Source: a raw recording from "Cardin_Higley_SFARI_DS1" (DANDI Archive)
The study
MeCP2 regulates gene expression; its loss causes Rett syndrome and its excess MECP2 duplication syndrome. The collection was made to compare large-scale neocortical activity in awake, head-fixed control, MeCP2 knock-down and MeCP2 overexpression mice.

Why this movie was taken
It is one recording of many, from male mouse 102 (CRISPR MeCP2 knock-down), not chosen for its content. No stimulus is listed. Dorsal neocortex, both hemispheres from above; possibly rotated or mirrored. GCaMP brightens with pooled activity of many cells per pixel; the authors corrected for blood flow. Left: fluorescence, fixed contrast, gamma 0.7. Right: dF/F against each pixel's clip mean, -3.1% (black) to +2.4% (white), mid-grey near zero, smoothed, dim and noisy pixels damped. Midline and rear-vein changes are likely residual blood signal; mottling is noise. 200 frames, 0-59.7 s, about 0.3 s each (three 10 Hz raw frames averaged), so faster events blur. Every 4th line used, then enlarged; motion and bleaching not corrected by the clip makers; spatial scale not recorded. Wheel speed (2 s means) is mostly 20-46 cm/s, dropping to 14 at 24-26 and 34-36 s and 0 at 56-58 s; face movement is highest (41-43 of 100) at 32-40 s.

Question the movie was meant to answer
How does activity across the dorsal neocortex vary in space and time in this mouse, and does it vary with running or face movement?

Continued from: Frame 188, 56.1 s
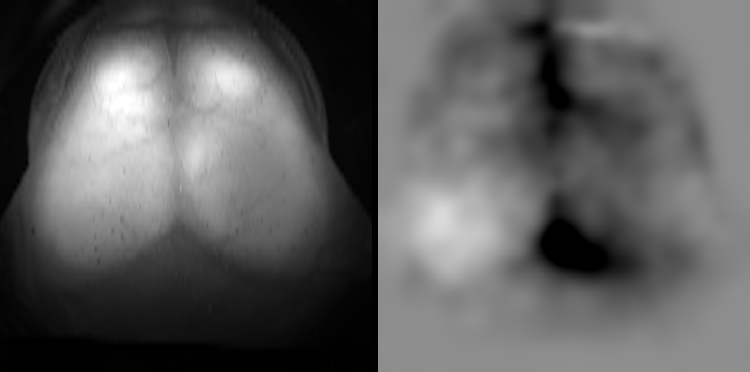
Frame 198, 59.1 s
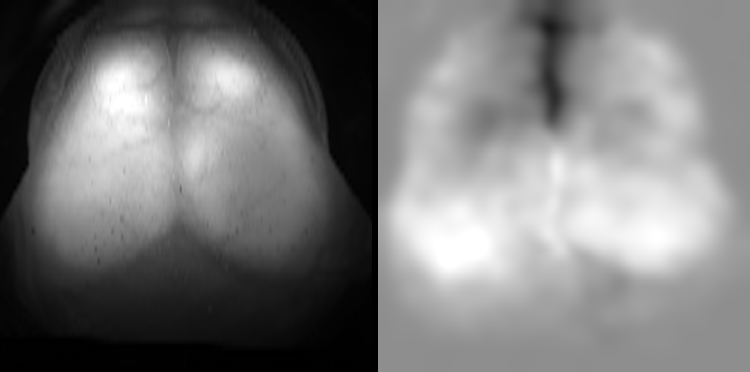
Both hemispheres fall to the lowest level of the clip while the mouse is stopped, then posterior cortex surges around the time running resumes. The one-sided posterior patch is gone by 56.4 s, all cortex is about 1.9% below its mean at 57.0 s, and paired central regions, probably limb sensorimotor cortex, are deepest, at least 3% below. Most cortex partly recovers at 57.6 s, but these regions stay distinctly low, about 2.4% below their mean through 58.5 s, as expected if limb motor and sensory drive has dropped. This restores some of the link with slowing that I weakened at 40.2 s. The black midline merges with them at 57.0 s, so venous signal probably deepens that trough, but they later stand apart from it.

By 59.1 s posterior and lateral cortex, probably including visual areas, is strongly active on both sides, while central regions have only returned to near their mean, resembling 24.9-25.5 s. Resumed arousal or visual and thalamic drive could produce this. The surge peaks away from the sinus, favouring neurons, though the black wedge's disappearance may add to it.

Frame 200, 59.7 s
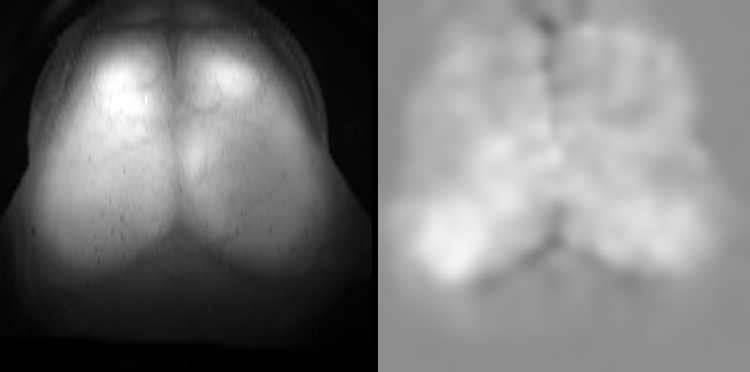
The posterior surge peaks in paired, probably visual, areas at 59.4 s and spreads through medial cortex into the central regions, ending their low phase. Central and posterior cortex start to rise together at 58.8 s, but the probable limb sensorimotor areas climb from a deeper trough and so pass their mean about one frame later, much as at 25.2-25.5 s. Renewed running could re-engage them through limb and arousal input, though 2 s wheel means cannot time this. At the peak the rear wedge is less bright than posterior cortex, which strengthens the case for synchronized posterior firing.

By 59.7 s the surge has lost about a third of its height but is still broad, highest in the posterior patch of one side. A fall of that size in 0.3 s is probably compatible with easing firing, calcium clearance and GCaMP decay; the thin dark line now tracing the posterior margins suggests some venous change as well.

Over the minute, mostly bilateral swings occur within ongoing running, so speed alone does not set activity. Frontal and central signal does follow speed moderately across 2 s bins, while posterior signal does not, and much of that relation comes from the central drops around slowing and stopping.

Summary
Cortical neurons admit calcium when they fire, so GCaMP reports pooled spiking and dendritic and axonal activity across both hemispheres. Shared thalamic and neuromodulatory drive, with callosal connections, probably keeps the two sides largely matched. While the mouse ran, cortex dipped together at irregular times (0.6, 5.1, 6.9, 8.7-10.2, 13.8, 17.1 and 19.2-19.5 s). As the mouse slowed, all cortex fell, most in paired central regions, probably limb sensorimotor cortex (24.6-24.9 s), then rebounded by 25.5 s, highest posteriorly and medially. A medial surge followed at 28.2 s, a central rise at 29.4-31.8 s, and posterior-lateral activity at 33.3-35.1 s. Dips at 37.2 and 38.7 s fell within high face movement. Frontal-central bursts from 43.8 s led to a broad peak at 48.0 s, a collapse at 48.6-48.9 s and a return by 50.7-51.6 s. Around the stop, one posterior area stayed active to 56.1 s, then cortex fell to its lowest level (57.0 s), with central regions low through 58.5 s. Posterior cortex surged at 59.1-59.4 s and had eased by a third at 59.7 s. Large midline swings were probably residual blood signal and sometimes contaminated cortex.

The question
Partly. Activity varies mainly as bilateral swings lasting from under a second to several seconds, with frontal-central, medial and posterior-lateral patterns and brief one-sided differences. Across 2 s bins, frontal and central signal follows wheel speed moderately (correlation about 0.65), posterior signal does not (about -0.1). Without the bins at 24-26 and 56-58 s, the central correlation falls to about 0.3, and no distinct central trough accompanied slowing at 34-36 s. In other mice, limb motor cortex also depolarizes with speed while visual areas differ (PMC5883328). Paired central troughs near stops also occur in another recording of this mouse, another knock-down mouse and a control, so they are not evidence of a MeCP2 effect. Many swings occur within running (13.8, 28.2, 48.6 s). Face movement shows little relation once the stop is set aside. The anterior midline, probably venous, follows speed most closely (0.84), so blood signal may add to the frontal link.

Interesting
1. Central regions fell deepest around slowing and stopping (24.6-24.9, 57.0-58.5 s), then rose together with a larger posterior surge. Lost limb motor and sensory drive, followed by an arousal-linked rebound, could explain this. Confidence is moderate for the trough, which recurs in other recordings, and low for its cause. Aligning many stops and restarts to unaveraged wheel and pupil traces, in darkness and light, would test this.

2. Posterior areas, probably visual, were briefly unequal: one side led at 33.3-33.9 s, the other at 55.5-56.1 s. The bias switched sides, suggesting changing visual input or transient loss of callosal matching rather than a fixed defect. Confidence is low, because brain tilt could contribute. Atlas-registered recordings from control and knock-down littermates, with eye tracking, would test it.

3. The rear sinus signal reversed within 0.3 s (11.4-12.0 s) and often diverged from cortex, as at 50.7 s; unlike the anterior midline, it did not follow speed. No in-plane brain shift was measurable, so venous pressure is likelier than sideways movement, though depth movement remains possible. I am fairly confident that it is mainly not neural, since GFP without a calcium sensor also changes with locomotion (PMC12119086), but unsure of the mechanism. Calcium-independent reflectance or GFP-control imaging, with abdominal EMG, could separate the causes.

